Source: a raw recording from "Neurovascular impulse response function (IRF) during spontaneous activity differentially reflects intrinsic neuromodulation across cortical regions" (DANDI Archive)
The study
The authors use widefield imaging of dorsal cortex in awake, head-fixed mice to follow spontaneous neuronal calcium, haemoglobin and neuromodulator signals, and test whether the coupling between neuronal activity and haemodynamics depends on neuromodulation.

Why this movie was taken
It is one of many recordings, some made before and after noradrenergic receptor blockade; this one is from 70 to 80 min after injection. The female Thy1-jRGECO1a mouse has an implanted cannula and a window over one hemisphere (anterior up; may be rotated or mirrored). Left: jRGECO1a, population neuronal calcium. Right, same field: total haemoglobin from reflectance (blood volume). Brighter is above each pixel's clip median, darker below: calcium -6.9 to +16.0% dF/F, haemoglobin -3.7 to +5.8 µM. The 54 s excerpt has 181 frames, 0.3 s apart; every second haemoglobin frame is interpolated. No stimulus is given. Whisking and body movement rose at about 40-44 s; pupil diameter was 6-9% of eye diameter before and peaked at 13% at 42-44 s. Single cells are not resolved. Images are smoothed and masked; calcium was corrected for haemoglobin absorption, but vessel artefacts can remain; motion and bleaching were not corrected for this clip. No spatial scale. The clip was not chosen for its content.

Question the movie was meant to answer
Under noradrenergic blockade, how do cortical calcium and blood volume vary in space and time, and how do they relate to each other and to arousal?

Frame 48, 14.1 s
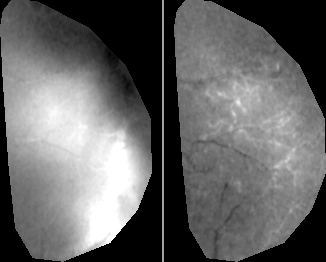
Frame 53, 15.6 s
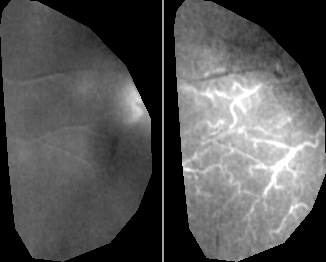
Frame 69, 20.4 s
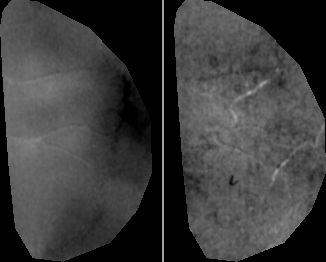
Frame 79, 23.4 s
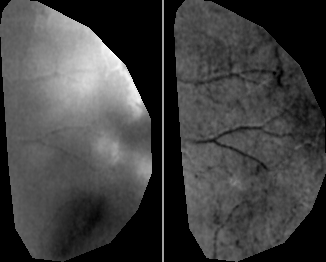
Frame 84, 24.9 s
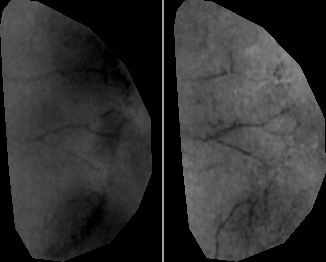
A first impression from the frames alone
Burst, brief lapse, larger rebound: the same temporal motif recurs in different cortical networks. Seen in frames and notes: central/lateral-posterior neurons are active at 13.2 s, lapse at 13.5 s and rebound to their strongest level at 14.1 s. Frontal-anterolateral neurons are modestly active at 26.1 s, lapse at 26.4 s and fire intensely at 26.7 s. Posterior neurons fire at 34.8-35.4 s, fall silent at 35.7 s and return much more strongly at 36.3-36.6 s. Blood volume barely moves over the lapses, so absorption is an unlikely cause. Inference: a short shared silence may prime the next burst, through recovery from adaptation, synchronised inhibition or thalamic rebound. Slow-oscillation down-up transitions are known to do this in sleep or drowsiness. Here the motif appears region by region, with adrenergic receptors blocked. The notes explain each case alone, not the shared rule.

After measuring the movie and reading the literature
Cortical bursts often grow after a brief dip
In some recordings of quiet, small-pupilled mice under noradrenergic blockade, a cortical burst that follows a deep, sub-second dip is on average somewhat larger than the burst before it, but many pairs shrink instead, and neither the cause nor a role for the drug is shown.

Tests that could not be run come first: there is no EEG, no thalamic manipulation and no full-rate or ten-minute recording, and dips last only one or two samples. Cause is therefore untested.

The reader's three examples are real. Central, frontal-anterolateral and posterior cortex each fire, drop for a frame and then reach 13.7, 11.2 and 13.8%. The same area is active before and after, and blood volume is smooth. The first dip is hemisphere-wide, and one lateral-posterior 'rebound' is only 1.06-fold.

It is a tendency, not a rule. Opposite pairs occur, one immediately after the frontal burst, 19 of 31 dip times grow, and triplets are no commoner than in phase-randomised data. Still, the average second burst is larger: +0.46 SD in the main clip, with the same sign under other parcellations.

Calcium indicators decay slowly enough to lift a later burst, so I built a null that randomises activity and passes it through the decay. With a 0.25 s time constant, the bias exceeds the null in 2 of 4 blocked clips, one per mouse; two are borderline (p=0.052, 0.076) and neither unblocked clip shows it. It survives removal of the slow envelope in the same two clips, and is not seen across shallow dips, which points to the deep dip rather than gradual build-up. Dip depth also carries more information about the next burst than the null in 4 of 4 blocked clips at this decay. My first draft said the reverse because it lacked that comparison.

Evidence against must be kept. With a slower decay (0.4-0.6 s) the bias is lost in two blocked clips, exact time-reversed activity can recreate it in the main one, and deconvolution at 0.4 s leaves nothing significant there. Within deep triplets, depth does not predict rise in any clip singly; all six combined do (p=0.025). Single-cell decay is faster than these values, but the bulk-signal decay was not measured.

Data handling could contribute: every third 10 Hz frame was kept, 0.2% of pixels are clipped, pixels were smoothed and averaged into regions, and the excerpt is 54 s. Aliasing looks limited but is not excluded.

Drug and arousal cannot be separated: blocked clips also have smaller pupils and larger signals, and the blocked-unblocked difference is 0.13 SD (SE 0.09). A small pupil and still whiskers suggest drowsiness (inference). Nearest opened work links longer silence to larger LFP slow waves; growth from burst to burst across deep dips was not found in what I read.

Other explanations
1. Indicator summation (a later burst rides on the earlier tail). For: the bias shrinks after deconvolution (+0.46 to +0.16 at 0.25 s, +0.07 at 0.4 s); exact reversed activity reconvolved at 0.4-0.6 s gives +0.42 to +0.53 in the main clip. Against: the randomised-activity null with the same decays averages only +0.14 to +0.17 and main exceeds it (p=0.004, 0.008); single-cell half-decay is 110-180 ms. The two nulls disagree at slow decay, so this is not excluded. About 0.3 as main cause.
2. Gradual build-up unrelated to the dip. Against: bias survives envelope removal and is absent at shallow dips. For: in 302 60-70 the envelope carries it (p=0.040). About 0.1.
3. Chance or selection of favourable pairs. For: 19/31 dip times, one of three fresh blocked clips significant. Against: the four blocked clips combined p=0.0001; this combination includes the hypothesis-generating clip and treats clips from the same mouse as independent. About 0.1.
4. Drug effect versus arousal or signal size: not separable. Blocked minus unblocked excess +0.13 SD (SE 0.09); same mouse +0.24 (SE 0.11), single-clip comparison.
5. Haemoglobin or motion: haemoglobin smooth across dips, vessel-scale SD 0.39 versus 3.24; haemoglobin is interpolated, so a one-frame change could be missed. Below 0.05.
6. Aliasing at 0.3 s: little power near Nyquist, but the 10 Hz data were unavailable.

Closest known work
Nearest opened: PMC9942432 (opened, passages). Same: in mice, longer low-activity segments accompany larger LFP slow waves (r=0.52), and occur in NREM, REM and wake. Differs: it relates silence duration to LFP wave size, not to growth from one population burst to the next. Left as new: a small-then-large order bias around deep dips in mesoscale calcium, in 2 of 4 blocked clips.
PMC7835516 (opened, passages): widefield calcium in isoflurane burst suppression; delta-frequency waves recur within bursts, some local. Differs: anaesthetised rats; no growth test in the passages read.
PMC8790481 (opened, passages): model of local and global slow oscillations from adaptation. Differs: human model, no such amplitude rule in the passages read.
PMC7900541 (opened, passages): up-state versus following down-state duration; opposite order.
PMC8802326 (opened, passages): sleep signs in head-fixed mice.
PMC6181368 (opened, passages): indicator decay.
PMC12632314 (not opened, abstract only): induced ON/OFF periods in awake mice.

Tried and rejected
Withdrawn from my first draft: 'deeper dips do not prime bigger bursts'. I had read a negative depth coefficient without a null; surrogates are more negative in the blocked clips. The deep-versus-shallow contrast (25% vs 57% growth) is confounded by first-peak size (1.68 vs 0.81 SD) and is not used for either side.
Independent-phase surrogates were replaced by common-phase ones. A forward simulation had unrealistic triplet counts. Growth proportions do not separate blocked from unblocked clips (108/176 vs 46/82, p=0.50).
Could not run: full 10 Hz and ten-minute data, dip duration (1-2 samples), EEG, thalamic silencing.

